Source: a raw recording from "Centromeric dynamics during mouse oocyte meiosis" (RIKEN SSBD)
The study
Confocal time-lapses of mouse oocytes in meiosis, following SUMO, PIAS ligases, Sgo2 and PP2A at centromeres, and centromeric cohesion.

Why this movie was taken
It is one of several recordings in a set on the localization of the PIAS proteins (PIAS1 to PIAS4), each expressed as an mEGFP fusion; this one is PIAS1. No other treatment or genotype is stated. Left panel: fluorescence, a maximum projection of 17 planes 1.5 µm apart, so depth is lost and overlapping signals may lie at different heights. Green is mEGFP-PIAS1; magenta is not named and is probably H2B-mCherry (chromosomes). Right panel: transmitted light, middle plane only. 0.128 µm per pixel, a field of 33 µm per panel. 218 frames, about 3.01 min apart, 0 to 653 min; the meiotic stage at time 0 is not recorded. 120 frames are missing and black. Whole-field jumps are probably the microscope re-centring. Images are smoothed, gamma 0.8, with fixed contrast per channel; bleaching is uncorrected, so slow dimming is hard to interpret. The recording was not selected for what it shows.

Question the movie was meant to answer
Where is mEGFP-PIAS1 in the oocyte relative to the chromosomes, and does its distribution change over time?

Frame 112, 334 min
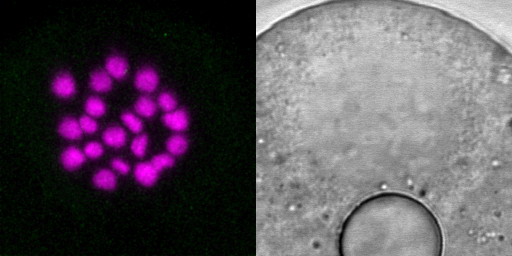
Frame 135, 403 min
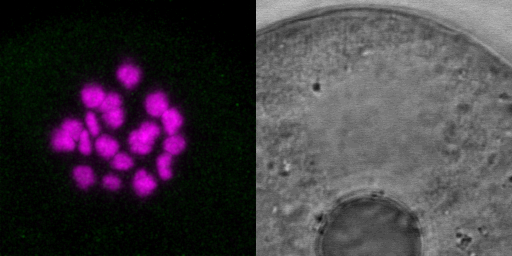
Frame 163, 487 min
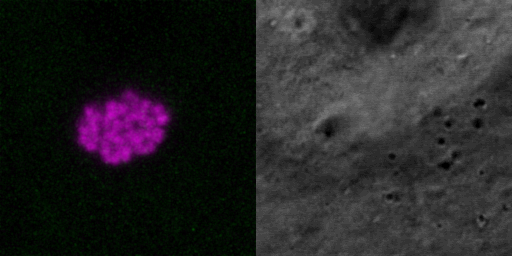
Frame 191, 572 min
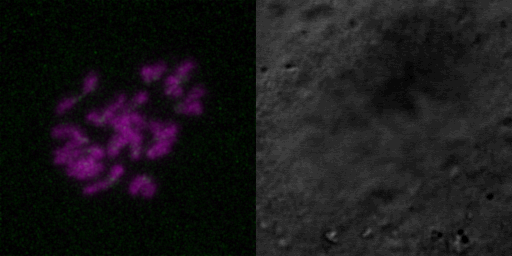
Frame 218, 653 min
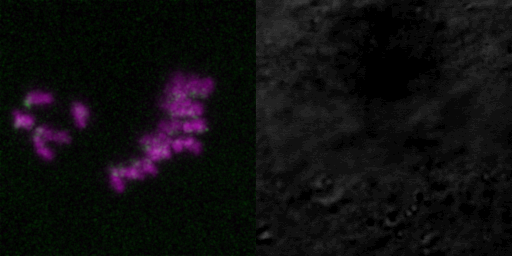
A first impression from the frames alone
PIAS1 rebinds chromosomes between the two divisions, after being undetectable on condensed bivalents throughout meiosis I. Seen: mEGFP-PIAS1 shows no consistent chromosomal signal from 42 to 487 min. Foci appear at about 491 min, while the dyads are still one packed mass, and roughly triple between 572 and 653 min. The H2B-like signal was brighter during meiosis I, when PIAS1 was absent, so bleed-through and imaging depth are poor explanations. Inference: condensation alone does not decide PIAS1 binding. A switch at the meiosis I to II transition could, such as phosphatase activity after the Cdk1 dip, binding sites exposed when homologues separate, or a new SUMO-dependent platform. Cdk1 normally rises again on entry to meiosis II, yet the signal keeps increasing, so simple exclusion by Cdk1 does not fit well. The foci are weak and the cause is unknown.

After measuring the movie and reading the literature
PIAS1 returns to chromosomes after first meiotic division
In 3 of 3 filmed mouse eggs that completed the first meiotic division, the fluorescent SUMO-attaching enzyme PIAS1 came back to the egg's chromosomes as spots after the homologous pairs parted, having been absent or very weak before; the source study very probably already shows this.

Mouse oocytes enter their second meiotic division without returning to interphase, and sister chromatids must stay joined near their centromeres through that gap. This movie asks where the SUMO ligase PIAS1 is meanwhile.

First, what is missing: no Cdk1 or phosphatase readout, centromere marker, mEGFP-alone control or raw 3D stack exists here. The cause of the return is untested, and the source paper could not be read.

The observation itself holds. PIAS1 fills chromatin of the intact nucleus, leaves as chromosomes condense, and is not detectable above cytoplasm through meiosis I in the main movie. Sister sets part at about 430 min. Foci exceed background at 491 min, while dyads are still packed, and mean chromosomal excess rises 3.5-fold from 572 to 653 min, after a dip near 530.

Bleed-through is excluded in this movie because red is brightest when green is absent, and cytoplasmic green is flat at onset. Maximum projection could hide weak meiosis I binding, so the claim is 'not detectable', not 'absent'; it would not create persistent foci on spread dyads.

The return occurs in 3 of 3 PIAS1 oocytes that complete anaphase I, and in 3 of 4 that enter it. L15 goes from negative contrast to very strong foci, at the apex of V-shaped dyads where centromeres should lie. L10 also gains strong foci, but has a weak excess in meiosis I and declines at the end. So a clean meiosis I is seen in 2 of 3, and a continued rise in 2 of 3. L12, with unfinished anaphase and poor focus, shows none and is ambiguous. PIAS2 shows an excess on the packed mass at one sampled frame, so specificity to PIAS1 is not shown.

The interpretation is partly supported. Condensed chromosomes are unlabelled at one stage and labelled at another, so condensation alone does not decide binding. A change at meiosis I exit is the best inference. Rising protein may add to later growth, since cytoplasm brightens in L15 and L10. Exposure by homologue separation remains open: the polar-body set loads poorly in L15, but in L10 low polar-body protein explains its dimness.

This is very probably the source paper's own finding. PMC12436617, the nearest paper I opened, credits Ding et al. 2018 with showing that SUMO and PIAS maintain pericentromeric cohesin after anaphase I, and the file name places this recording in Figure 1B. Left as possibly new are only the course into meiosis II and the polar-body comparison, neither secure. The value here is a controlled confirmation, not a discovery.

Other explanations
1. Bleed-through from H2B: rejected in the main movie and L15, where green contrast is zero or negative with bright red, about 1%. In the other imaging set it may add a few units: PIAS4 L8 green excess (d 2-10) tracks red, and could explain L10's weak meiosis I signal; L10 foci later reach d 30-40.
2. Imaging depth or focus as sole cause: about 4%; red does not brighten late in the main movie, but depth was never corrected.
3. Rising fusion protein crossing a binding threshold: about 12% as sole cause. Main cytoplasm is flat at onset (3.6-3.8 vs 3.2-4.0). Against me: L15 cytoplasm goes 11-13 before, 9 at frame 169, 15 at 177, 22 at 215; L10 goes about 20 to 25 to 35. It may contribute to the later growth. The ring may include haze from the foci.
4. Homologue separation exposing sites as sufficient cause: about 13%, open. L15 polar-body set: p98/cytoplasm 2.5-3.4 vs 10-12 in the oocyte, against it. L10 polar body: ratios similar to or higher than the oocyte's (4-22 vs 3-7), though on nearly dark cytoplasm and noise-limited, so not against it. L12, with homologues not fully parted and no loading, would even fit this rival.
5. Overexpression or tag: no mEGFP-alone movie; cannot be excluded.

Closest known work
Nearest opened: PMC12436617, which cites Ding 2018 for SUMO/PIAS maintaining pericentromeric cohesin after anaphase I, targets unknown. Same: stage, ligase family, chromosome region. Different: no PIAS1 time course in the passages read. Left as possibly new: only the time course into meiosis II and the polar-body comparison, both unchecked against the source.
Ding et al. 2018 (no PMC id found; not opened): same dataset and very probably the same observation.
PMC9194678 (opened): SUMO at pericentromeric heterochromatin of mouse oocytes; about PML; no PIAS match shown.
PMC11496499 (opened): Aurora-B SUMOylated in oocytes; no PIAS1 in the passages shown.
PMC8629431, PMC8013787 (opened): cohesin protection at meiosis I-II; no match for SUMO or PIAS.
PMC6955592 (opened): cohesin review; no SUMO or PIAS passage seen.
PMC5222697 (abstract only): C. elegans PIAS in congression; different species and timing.
PMC3317942 (abstract only): Cdk1 phosphorylates Ubc9 and increases SUMOylation; not PIAS1 location.

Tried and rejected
Bleed-through, focus/depth and rising expression as sole causes in the main movie. Single bright pixels in meiosis I are not reproducible foci. Polar-body difference: striking in raw numbers, but after normalisation kept in L15 only; not claimed. A common onset time: rejected; foci are clear about 20-25 min after separation in L10, weakly at about 20-30 and clearly at about 40-55 in L15, about 60 in main, and this depends on brightness. 'Continuous increase' as a general rule: rejected, 2 of 3. PIAS1-specificity against PIAS2: not established, because of the frame 160 excess. L12 as support for a meiosis I-exit switch: withdrawn, ambiguous.

